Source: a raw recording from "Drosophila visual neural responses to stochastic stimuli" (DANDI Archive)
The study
The authors image motion-detection neurons in the optic lobe of living fruit flies viewing visual stimuli, and manipulate single cell types to ask how the timing of excitatory and inhibitory inputs relates to speed tuning. T4 (light edges) and T5 (dark edges) are direction-selective; T4 receives excitation from Mi1 and Tm3 and inhibition from Mi4 and CT1.

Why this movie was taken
It is one of many recordings across genotypes, including controls, not chosen for its content. A female fly with Mi4 synaptic output blocked by tetanus toxin (T4T5_GC6f_Mi4_TNT); T4 and T5 express GCaMP6f, brighter when calcium rises; two-photon, 930 nm. Left: fluorescence, fixed contrast. Right: dF/F against each pixel's 25th percentile in the clip, -43.6% (black) to +541.1% (white), dim pixels damped. First 780 of 12762 raw frames, 4 averaged per frame (about 0.31 s each at the stated 13 Hz; a header saying 3 Hz is taken as an error), 0-59.69 s. Stimulus identity and times are not stored; scale unknown. Smoothed 1 px; apparently already motion-corrected, so black margins or jumps may be artefacts; horizontal stripes or uniform flicker are probably stray stimulus light. No bleaching correction. Orientation is arbitrary; no structures are labelled.

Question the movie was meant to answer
With Mi4 output blocked, does T4/T5 calcium fluorescence change during this part of the session, and if so where and when?

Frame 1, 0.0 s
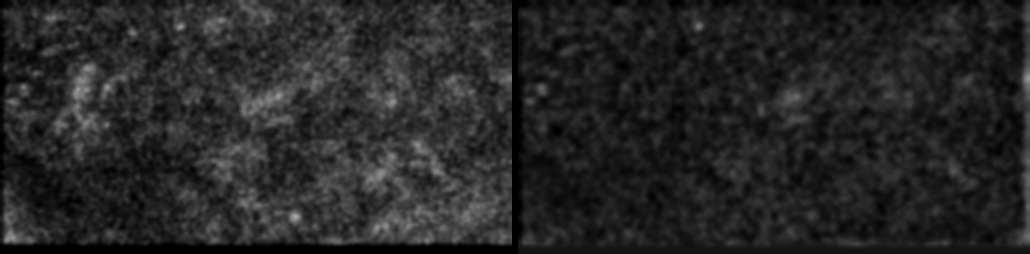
T4 and T5 neurons turn light arriving at neighbouring points of the eye into direction-selective signals: T4 dendrites in the medulla respond to moving light edges, T5 dendrites in the lobula to dark ones, and both send axons to the lobula plate, where terminals sort into four layers by preferred direction. Known work gives T4 fast excitation from Mi1 and Tm3 at the centre of its dendrite and delayed GABA-type inhibition from Mi4, CT1 and C3 at its base, so that offset and delay favour one direction (PMC6338461). Here tetanus toxin cleaves synaptobrevin in Mi4 and should silence its vesicle release, removing one inhibitory arm from T4 while leaving CT1 and C3 in place; T5 has CT1 as its only columnar inhibitory input and does not rely on Mi4 directly. GCaMP6f then reports whether calcium still rises in these neurons, though it cannot separate T4 from T5 where both are labelled.

At the start the population is mostly quiet. Basal GCaMP6f outlines faint, patchy neurites, probably neuropil of dendrites or axon terminals, with no cell bodies or layers I can assign confidently. The whole field sits evenly about 20% above baseline, too uniform to be neuronal; beyond that, only a small mid-field patch, overlying brighter neurites, and a few specks are slightly raised. That could be weak local activity or noise, and one frame cannot decide. The bright margin is probably a motion-correction artefact.

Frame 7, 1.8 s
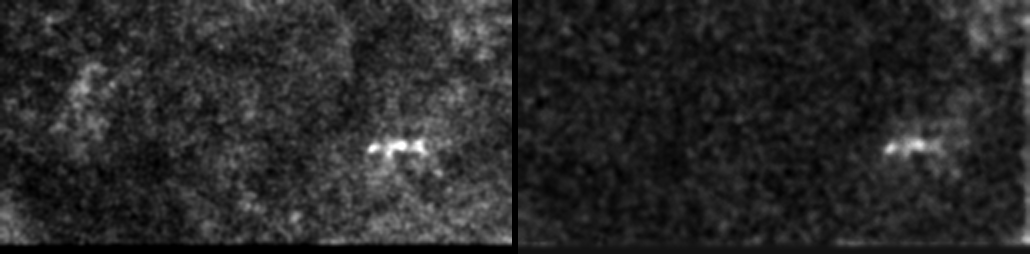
Calcium now rises strongly in one small group of T4/T5 neurites while most of the population stays quiet. By 0.3 s an arched, branching set of processes is bright. It fades by 0.9 s, roughly as fast as GCaMP6f can report a brief calcium rise ending. From 1.2 s an adjacent, overlapping strand takes over, and by 1.8 s it is a row of bright beads, probably varicosities or small terminals. The changing shape suggests that neighbouring neurites fired in turn, as when a stimulus crosses adjacent receptive fields, though spontaneous activity or a focus shift could contribute. The steady neurites on the opposite side argue against a large movement. A more diffuse patch near one corner also rises by 1.8 s.

Blocking Mi4 therefore does not abolish calcium signals here, but these could come from T5, and without a control nothing shows they are enhanced. The earlier mid-field patch vanished within 0.3 s, so it was either brief or noise.

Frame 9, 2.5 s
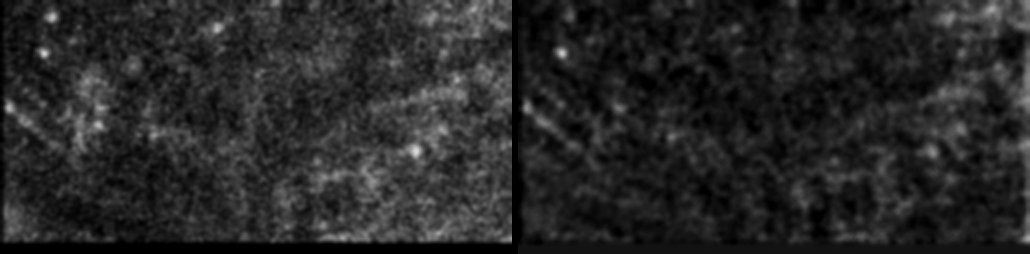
The brain has probably shifted in depth here, so a different slice of T4/T5 neurites now lies in the focal plane. By 2.2 s the beaded strand has dimmed and smoothed, with a faint limb leading away from it, while specks and a thin process appear at the opposite edge. By 2.5 s the strand is gone, leaving one bright spot nearby. Thin oblique fibres, probably axons or neurites in bundles, and isolated round puncta have appeared across the field. Even the steady neurites opposite have changed shape.

Local calcium decay could explain the strand's fading, but it would not readily reveal so many unrelated structures at once. A flash exciting scattered neurons remains possible, though the changed resting anatomy makes it less likely. The displaced anatomy appears only at 2.5 s, not while the branches exchanged activity from 0.3 to 2.2 s, so this shift does not explain away the earlier change from arch to beads. The raised dF/F at 2.5 s itself is not clear evidence of calcium entry or of losing Mi4 inhibition.

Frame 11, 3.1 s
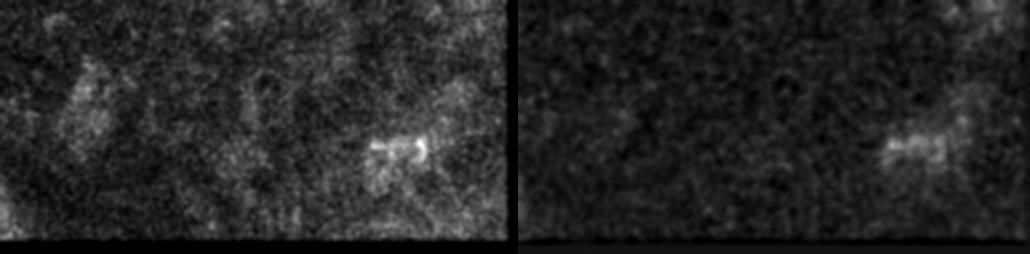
The brain is probably settling back toward its earlier depth, and with it a small group of T4/T5 neurites comes up bright again. By 2.8 s the oblique fibres and round puncta are blurring and fading together, and by 3.1 s they have nearly gone, while the steady neurites on the opposite side regain a compact, patchy outline. Such a joint reversal fits movement out of and back into the plane better than many neurons' calcium decaying at once, supporting the focus-shift reading.

Between 2.8 and 3.1 s a short, branched set of processes brightens abruptly beside the spot left at 2.5 s, with a weaker haze extending away from it. These are probably dendritic or terminal branches near the group active earlier. Because most other neurites stay near baseline, a local calcium rise is plausible. Calcium may have risen anew, or stayed high while out of focus; a renewed frame shift prevents choosing. Neither would show an effect of losing Mi4.

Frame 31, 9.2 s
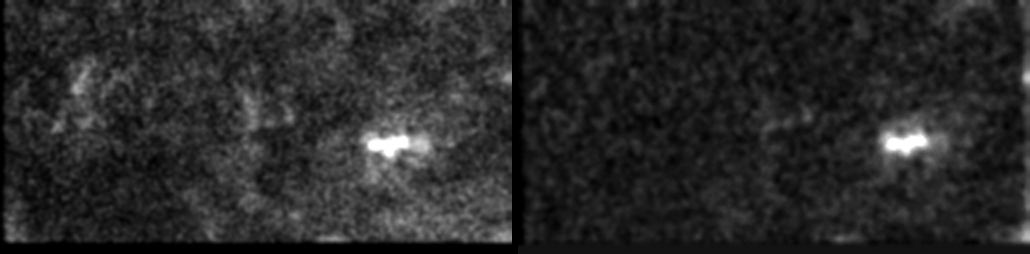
The same small group of T4/T5 neurites stays active for several seconds, while repeated brain movement through the focal plane makes its signal rise and dip. The short process is dim and broken at 4.0, 6.2 and 8.3 s, near or during three excursions in which small puncta appear near the opposite corner. It is bright at 5.2 and 9.2 s and intermediate at 7.1 s, when those puncta are gone. This repeated exchange of anatomy shows that many of the dips are movement.

Depth does not explain everything. Even in the displaced plane the process stays well above its surroundings, at roughly 60% of its in-plane level, so its calcium is probably high throughout rather than switching on and off. It also varies within what looks like one plane, being weaker at 7.1 s than at 5.2 s. Spontaneous or stimulus-driven input could sustain this, and nothing here shows which.

Most other neurites stay near baseline, so there is no sign of population-wide excitation with Mi4 blocked.

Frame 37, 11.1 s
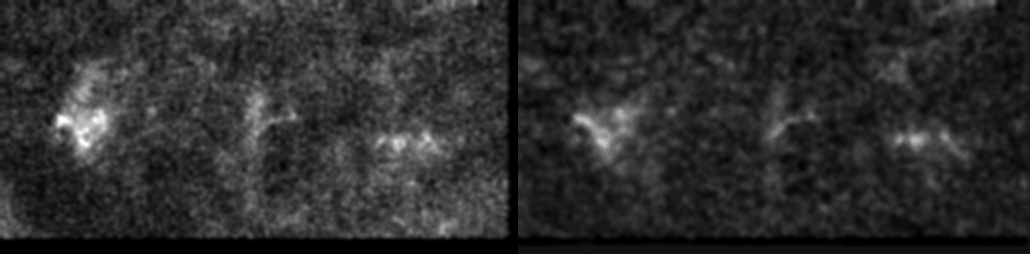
A second group of T4/T5 neurites probably takes up calcium here, while the group that dominated until now fades. The previously steady neurites opposite stay faint through 10.8 s, then their lower branches brighten sharply by 11.1 s. The adjoining upper limb changes much less and stays recognisable, and the puncta and oblique fibres of the earlier depth shifts do not return. A local calcium rise therefore fits better than movement, and GCaMP6f is fast enough to rise within one 0.3 s step.

The original process is bright to 9.8 s, blurred and weak at 10.5 s, partly restored at 10.8 s and beaded by 11.1 s, so small movements may still contribute. Between them, a branched mid-field neurite rises from about 9.2 s, strongest near 10.8 s. The uniform background also starts to climb between 10 and 11 s, as stray light would if the stimulus screen were brightening. Two control flies with their inhibitory inputs intact show the same climb, and strong local activity beginning at 11.1 to 11.4 s. The opposite group's rise is therefore probably visual, perhaps the first response to a light edge, which would make T4 the likelier source. Activity remains patchy, and T4 cannot be separated from T5 directly.

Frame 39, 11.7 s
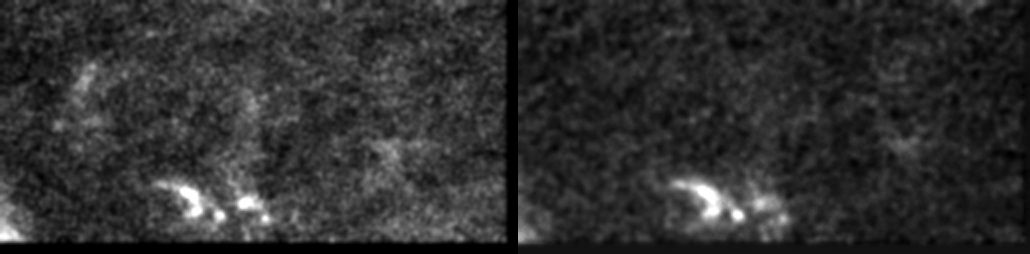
Calcium now probably passes along the T4/T5 neurites in turn, as a moving edge crosses their receptive fields. The lower branches of the opposite group, bright at 11.1 s, have dimmed by 11.4 s, while a band extends from them into previously quiet neuropil. By 11.7 s the near part of this band has faded, and its far end has become a thick curved process with beads beside it, near the top of the dF/F scale.

The upper limb of the first group and the faint mid-field neurite stay recognisable, and the earlier oblique fibres do not return, so a focus shift fits poorly. The background glow is still climbing, as stray screen light would during a brightening edge, and in two control flies activity also begins to step across the neuropil at 11.1 to 11.7 s. A coincidence of spontaneous events is therefore unlikely. The retinotopic map of these neurons would turn the edge's path into this ordered path of calcium. Most other neurites stay near baseline, so with Mi4 blocked the activity is brief and local, as it is in the controls.

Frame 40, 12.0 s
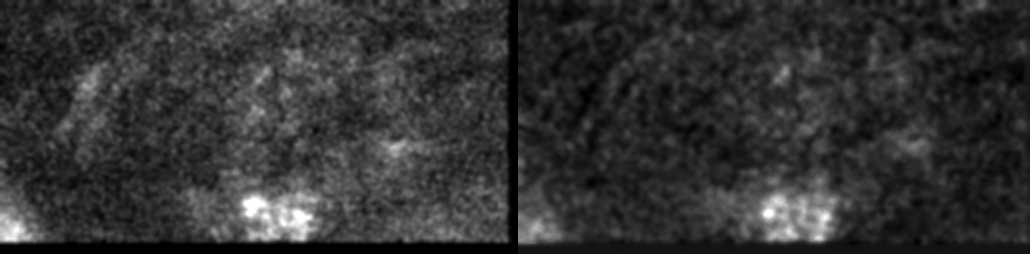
The response moves on to the next T4/T5 neurites, with calcium now high in a compact cluster just beyond the curved process. That process was near the top of the dF/F scale at 11.7 s and by 12.0 s has left a weak haze. Meanwhile, the faint beads beside it have become a tight group of bright varicosities or terminals, with one bead staying near its old position. So quick a loss suits a stimulus that has passed: in two control flies, neurites behind the moving activity typically keep about 40% of their peak after 0.3 s, and the fastest keep about 20% or less.

The cluster extends the sequence in the same direction, as an edge crossing retinotopic inputs should. The opposite group's upper limb has also become thin oblique strands, and the mid-field neurite has broken into specks, so a small depth change is possible, but the puncta of the earlier large shifts do not appear. Most neurites remain near baseline, so no widespread excitation is visible with Mi4 blocked.

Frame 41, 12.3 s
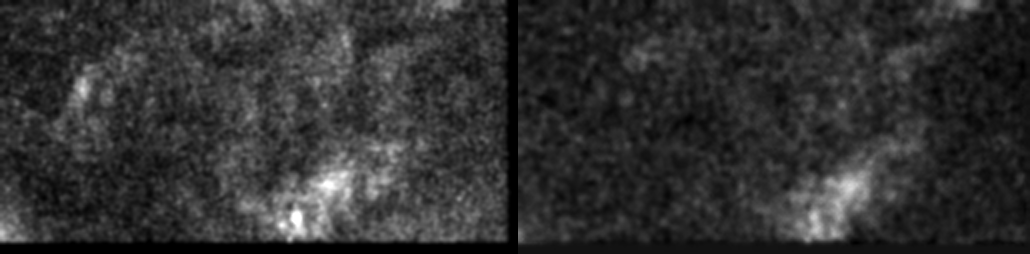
High calcium now lies in a neighbouring stretch of T4/T5 neurites, continuing away from the opposite group as in the previous steps. The compact cluster of 12.0 s has largely broken up: its brightest bead, on the side nearest the opposite group, is gone, and one varicosity near its far side seems to persist. From there a broader, hazier band runs obliquely into neuropil that was near baseline, reaching toward the small spot raised at 12.0 s. Its dF/F peaks lower than the beads did.

Neighbouring neurites responding in turn to a moving edge would look like this, each brightening for a few tenths of a second before the next. The bead's loss is no faster than the quickest losses in control flies, so movement is not needed to explain it, although the opposite group's upper limb has regained a compact patch and a small depth change is possible. The sequence is now well supported; its origin in T4 rather than T5 is only probable, and nothing isolates an effect of losing Mi4.

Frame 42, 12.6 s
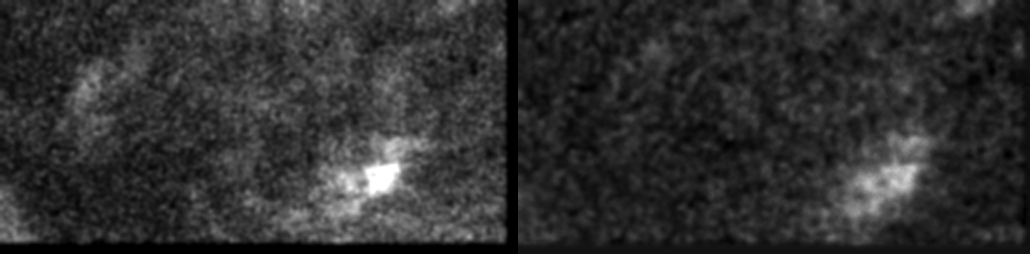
High calcium has moved one stretch further along the T4/T5 neurites, in the same direction as the last several steps. The varicosity that persisted at 12.3 s is gone, and the nearer end of the hazy band has fallen toward baseline. Just past the band's earlier peak, a compact patch of neurites or terminals has become the brightest structure in the field, with weaker branches trailing behind and a short limb ahead. That trail is what GCaMP6f decay should leave behind a moving front of activity.

This patch stands out less in dF/F than in raw fluorescence, so its neurites probably have a high baseline in this clip, from denser GCaMP6f or frequent activity.

The opposite group's upper limb stays in place but is dimmer and more diffuse, and the oblique fibres do not return, so any depth change looks modest. In two control flies activity is also crossing the neuropil at this moment. An orderly response to the stimulus is therefore present with Mi4 blocked, though its size cannot be compared between planes that cut different neurites.

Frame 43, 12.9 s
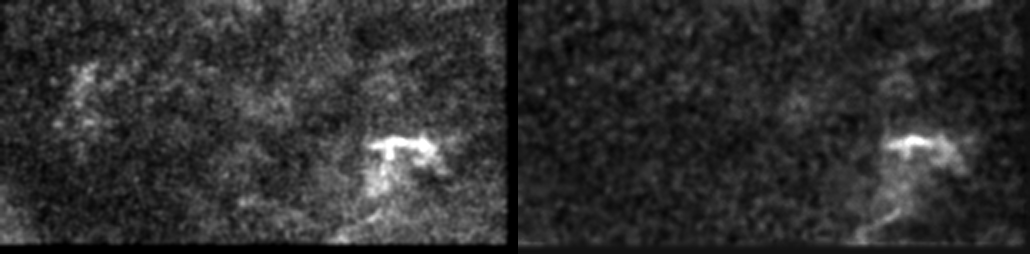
Calcium has probably risen further in the next stretch of T4/T5 neurites, while the stretch behind it starts to recover. Where only a weak limb lay ahead of the compact patch at 12.6 s, a thin arched process with a short side branch is now the strongest dF/F signal. Its far end turns into fainter, lumpy branches. The response has here re-entered the territory of the group that was active for the first eleven seconds: the arch lies almost where the beaded process was at 11.1 s, and its shape recalls the arched branches of 0.3 s. The same neurites, or close neighbours, can therefore be driven again within two seconds. The patch behind has dropped to a broad haze, a remnant that GCaMP6f decay explains.

The arch is much sharper than the limb it replaces, a thin fibre, probably an axon or neurite, has appeared behind the patch, and the opposite group's upper limb has broken into specks, so a small depth change may sharpen the picture. Most other neurites remain near baseline, as expected of a narrow moving front, and neither their quiet nor this sequence can be attributed to blocked Mi4.

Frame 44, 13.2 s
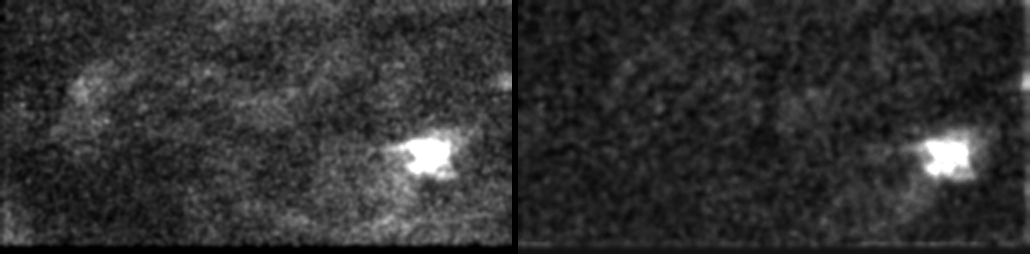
Calcium has probably risen steeply in the stretch of T4/T5 neurites just ahead of the arch, the strongest local response in this run of steps. The lumpy branches that were only moderately raised at 12.9 s are now a compact, jagged mass at the top of the dF/F scale, so its true peak is hidden. Its size and outline suggest several overlapping dendritic branches or terminals, perhaps from one or a few neurons. The mass covers much of the arched area active at 0.3 s, so these neurites are not newly recruited.

The arch has collapsed to a short tail, about as fast as the quickest losses behind the moving activity in control flies. The opposite group's upper limb is a compact patch again, as it was at 12.3 s without any such signal here, which favours a real calcium rise.

Since 11.1 s the active front has crossed about 70% of the width of the field, along a curved route and in one direction, as a moving edge would drive retinotopic neurons. Activity also takes 1.2 to 1.5 s to cross the imaged area in two control flies, over shorter paths, so sequence alone is not abnormal. The strength of this peak cannot be credited to lost Mi4 inhibition.

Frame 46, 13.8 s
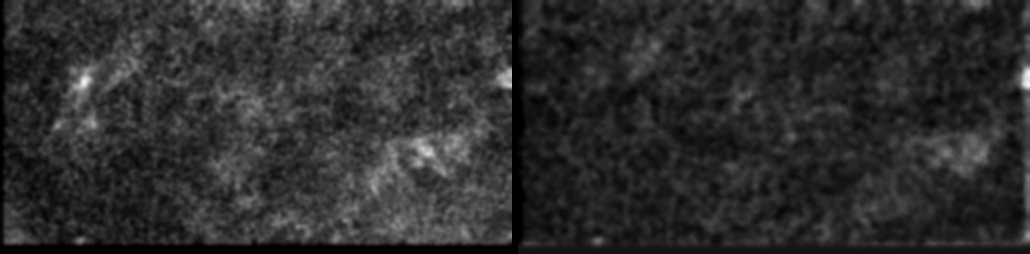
Calcium is probably falling in the strongly activated T4/T5 neurites, as entry stops and pumps and exchangers clear it. The saturated mass of 13.2 s drops by 13.5 s to a cluster of separate bright spots joined by haze, and by 13.8 s to a weak dF/F remnant in the same place, about a fifth of its recorded peak. In two control flies the neurites left behind by the moving activity keep about 40% after 0.3 s and 10% after 0.6 s, so the decay here looks ordinary, allowing for the hidden peak. The separate spots also support my guess of several overlapping branches or terminals.

Movement contributes little: the opposite group's upper limb sharpens to a bright spot by 13.5 s and an oblique strand by 13.8 s, with little matching dF/F.

The sequence has stopped, with no clear new stretch of neurites taking over. A spot at the field edge brightens, but margin artefacts make it unreliable. The edge has probably passed beyond these receptive fields, while the raised background suggests that the screen behind it stays bright. Despite blocked Mi4 output, the response ends quickly.

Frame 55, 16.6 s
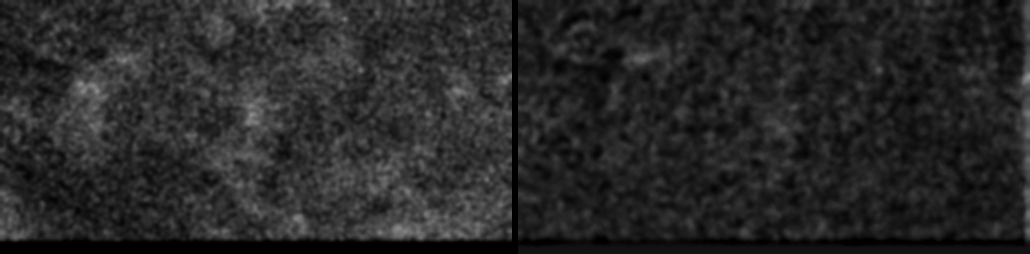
The T4/T5 neurites in this plane have probably returned to resting calcium and stay quiet for about two seconds. The strongly activated branches are only a faint dF/F haze by 14.2 s and merge with baseline by about 14.8 s, completing the decay begun at 13.5 s. The opposite group's bright spot and oblique limb stay recognisable until 15.7 s, so a large focus change does not easily explain this quiet. Their high raw fluorescence but low dF/F suggests dense GCaMP6f at rest rather than activity.

The uniform background remains well above its level before 10 s, as if the screen were still bright. These neurons therefore probably responded to the passing edge and not to steady brightness, which is what motion detectors should do; spontaneous activity also happens to be low. By 16.0 s the spot has become thin strands, and by 16.6 s a diffuse patch, so the plane has probably shifted slightly; the weak dF/F streak there is not clear calcium entry. With Mi4 blocked, sustained excitation is not visible after the response, as it is not in two control flies.

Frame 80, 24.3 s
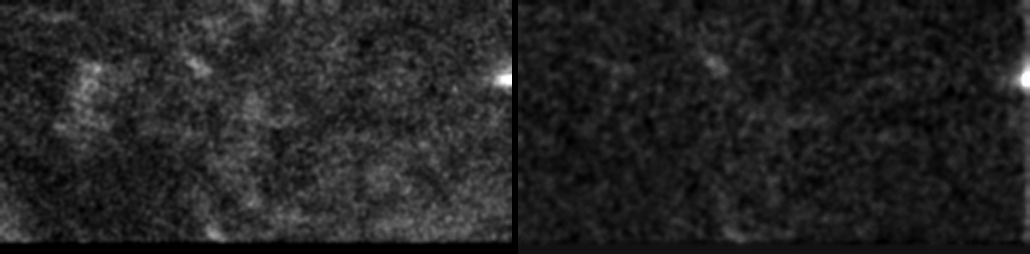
The T4/T5 neurites in this plane are quiet for long stretches, then a second, weaker bout of activity begins near 23.4 s. Earlier, a short process between the opposite group and the mid-field neurite flares at 19.1 s, and the mid-field neurite is raised at 19.7 to 20.0 s before returning to baseline by 20.3 s. At 23.4 s the opposite group brightens along its whole length, in dF/F as well as raw fluorescence, and fades over the next half second. A short segment beside it, close to the site active at 19.1 s, then peaks at 24.0 s and is dimmer at 24.3 s. The group keeps its shape, so calcium fits better than movement.

The uniform background is falling at this time, as if the screen were darkening, and a control fly shows travelling activity at about 23 to 25 s. A dark edge is a plausible cause, which would favour T5, the cell type without direct Mi4 input. The response is much weaker than the one at 11 to 13 s.

At the field edge opposite that group, a faint patch at 20.3 s becomes a process reaching the edge and flickers, brightest at 24.0 s. It may be a real neurite, but sideways drift could bring it into view, and its dF/F is untrustworthy. Mi4 block still produces no widespread excitation here.

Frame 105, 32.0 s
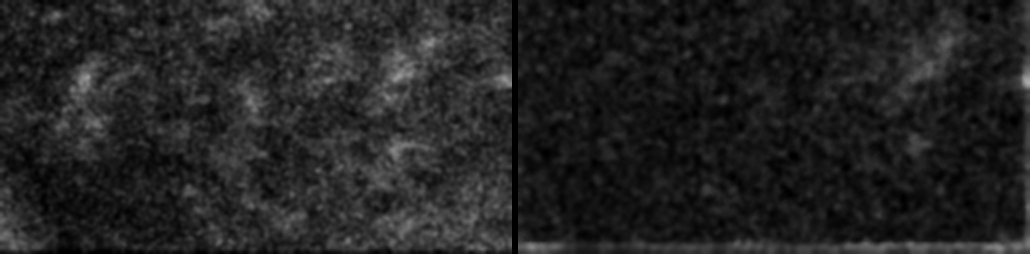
A broad stretch of T4/T5 neuropil on the far side from the opposite group probably holds modestly raised calcium for several seconds. It is near baseline at 25.5 s, only patchy at 26.8 s, and an oblique, hazy band by 28.3 s. The band is strongest at 29.5 to 30.2 s, with a faint patch toward mid-field, and weaker by 32.0 s, when a short process beside it rises slightly. Its breadth and slow course suggest many overlapping branches with weak or repeated input, unlike the brief, sharp sequence around 12 s.

The uniform background has fallen to a low, steady level, as if the screen were dark and still, and two control flies are quiet from 28 to 32 s. The band is therefore unlikely to be an answer to a moving edge, and it shows no travelling order. Slow drift is a serious alternative: the registration margin brightens steadily, and the opposite group changes from patch to thin strands and back, though it stays recognisable. The edge process vanishes by 25.5 s, is back by 26.5 s, peaks near 28.3 s, then fades; repeated transients or movement fit this flicker.

Activity remains regional with Mi4 blocked, and its cause is unresolved.

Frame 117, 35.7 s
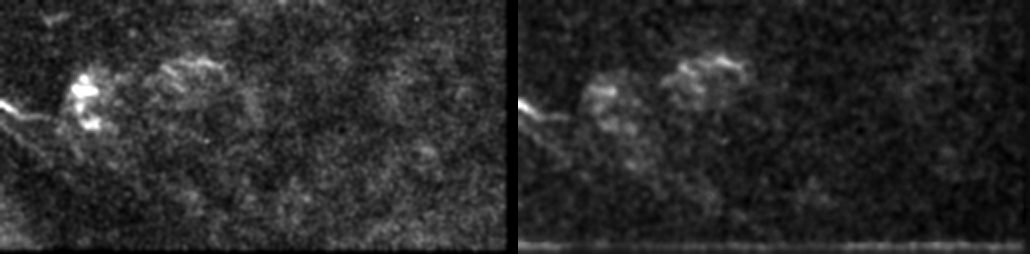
T4/T5 neurons probably respond to a second edge here, with calcium travelling the opposite way from the run around 12 s. All is near baseline at 33.8 s. A compact group between the mid-field neurite and the earlier broad band then rises at 34.2 s and by 34.5 s is a bright knotted cluster with a hazy oblique tail. By 34.8 s the cluster has dimmed and activity has spread as weaker branches below the mid-field neurite, toward the side of the opposite group, while a patch lights at that side's corner. At 35.4 and 35.7 s it arrives: an arched process brightens beside the opposite group, which forms bright spots, and a thin neurite, probably an axon, crosses the nearby field edge.

The puncta of the earlier depth shifts do not return, so calcium fits better than movement, though a small shift may sharpen the fibres. The background climbs again by about a sixth, as stray light would if the screen were brightening. In two control flies too, the order is reversed at 33.5 to 35.1 s compared with their earlier run. A light edge moving back is the simplest cause. Different neurites lead on the way back, so T4 subtypes with opposite preferred directions may be responding. Activity remains brief and local with Mi4 blocked.

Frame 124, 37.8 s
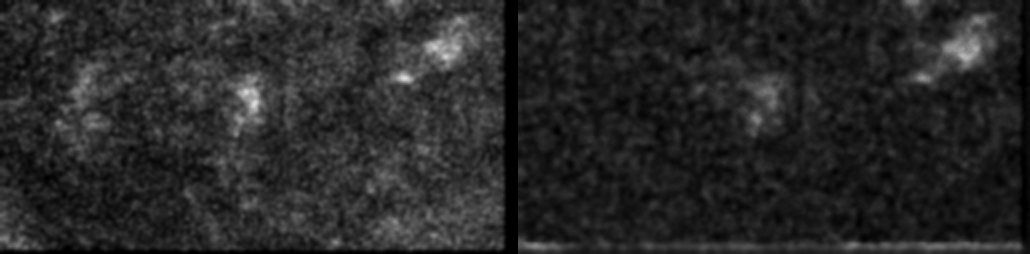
Calcium is declining behind the travelling response while two other groups of T4/T5 neurites become active. The opposite group's dF/F and the nearby edge neurite are largely gone by 36.0 s, soon after the response reached them. The arch fades more slowly, to about half over 0.9 s and close to baseline by 37.8 s. That is slower than most neurites behind the 12 s run, so its input probably tapers off gradually. Its fixed position makes a calcium rise convincing; small depth changes may have added to the opposite group's sharpness.

From 36.3 s a short process at the arch's far end, in mid-field, brightens, and from 36.6 s a separate group far from the opposite group rises steadily, becoming a strong cluster with a trailing branch by 37.8 s. The short process stands out more in raw fluorescence than in dF/F, suggesting a high baseline.

Arch to process could be neighbouring neurites responding in turn, but the distant group is not on that path and rises after the background has levelled off. A second feature of the stimulus, persistent input or spontaneous activity could drive it. Activity stays local, and nothing isolates an effect of Mi4 block.

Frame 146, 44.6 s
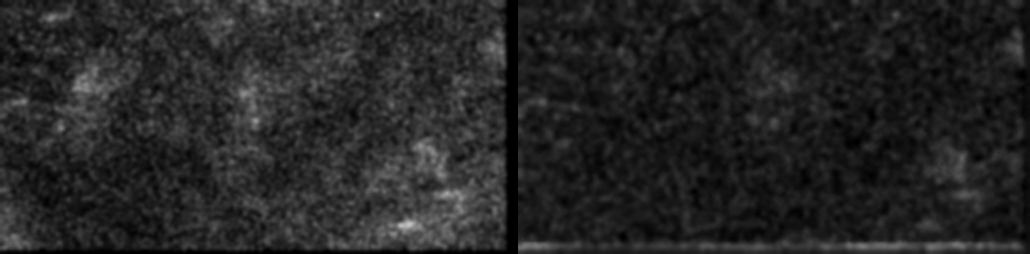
Calcium is probably falling in the distant cluster of T4/T5 neurites, while weaker activity continues in two other groups. The cluster holds near its peak to 38.8 s, is less than half as strong at 39.4 s and faint at 40.0 s, partly recovers at 40.9 s and is at baseline by 41.5 s. GCaMP6f decay alone would be faster and smooth, so input probably tapered off and recurred, although the changing outline also allows drift.

A neighbouring group appears by 38.8 s, in the territory of the neurites active in the first thirteen seconds. It thins to a streak at 40.9 s, forms compact branches by 43.4 s and is hazy by 44.6 s. Repeated weak input could do this, as could small depth shifts.

The short mid-field process stays moderately raised, fluctuating, to 43.4 s, then dims. Repeated input or slow drift could sustain it. The background stays high, as if the screen were bright, through nearly all of this, and begins to fall only after 44 s, about when the mid-field process dims; a link is possible but one instance cannot show it. At 44.6 s a few thin fibres near the opposite group suggest a slight focus shift, without the puncta of the earlier large ones. Nothing here isolates an effect of Mi4 block.

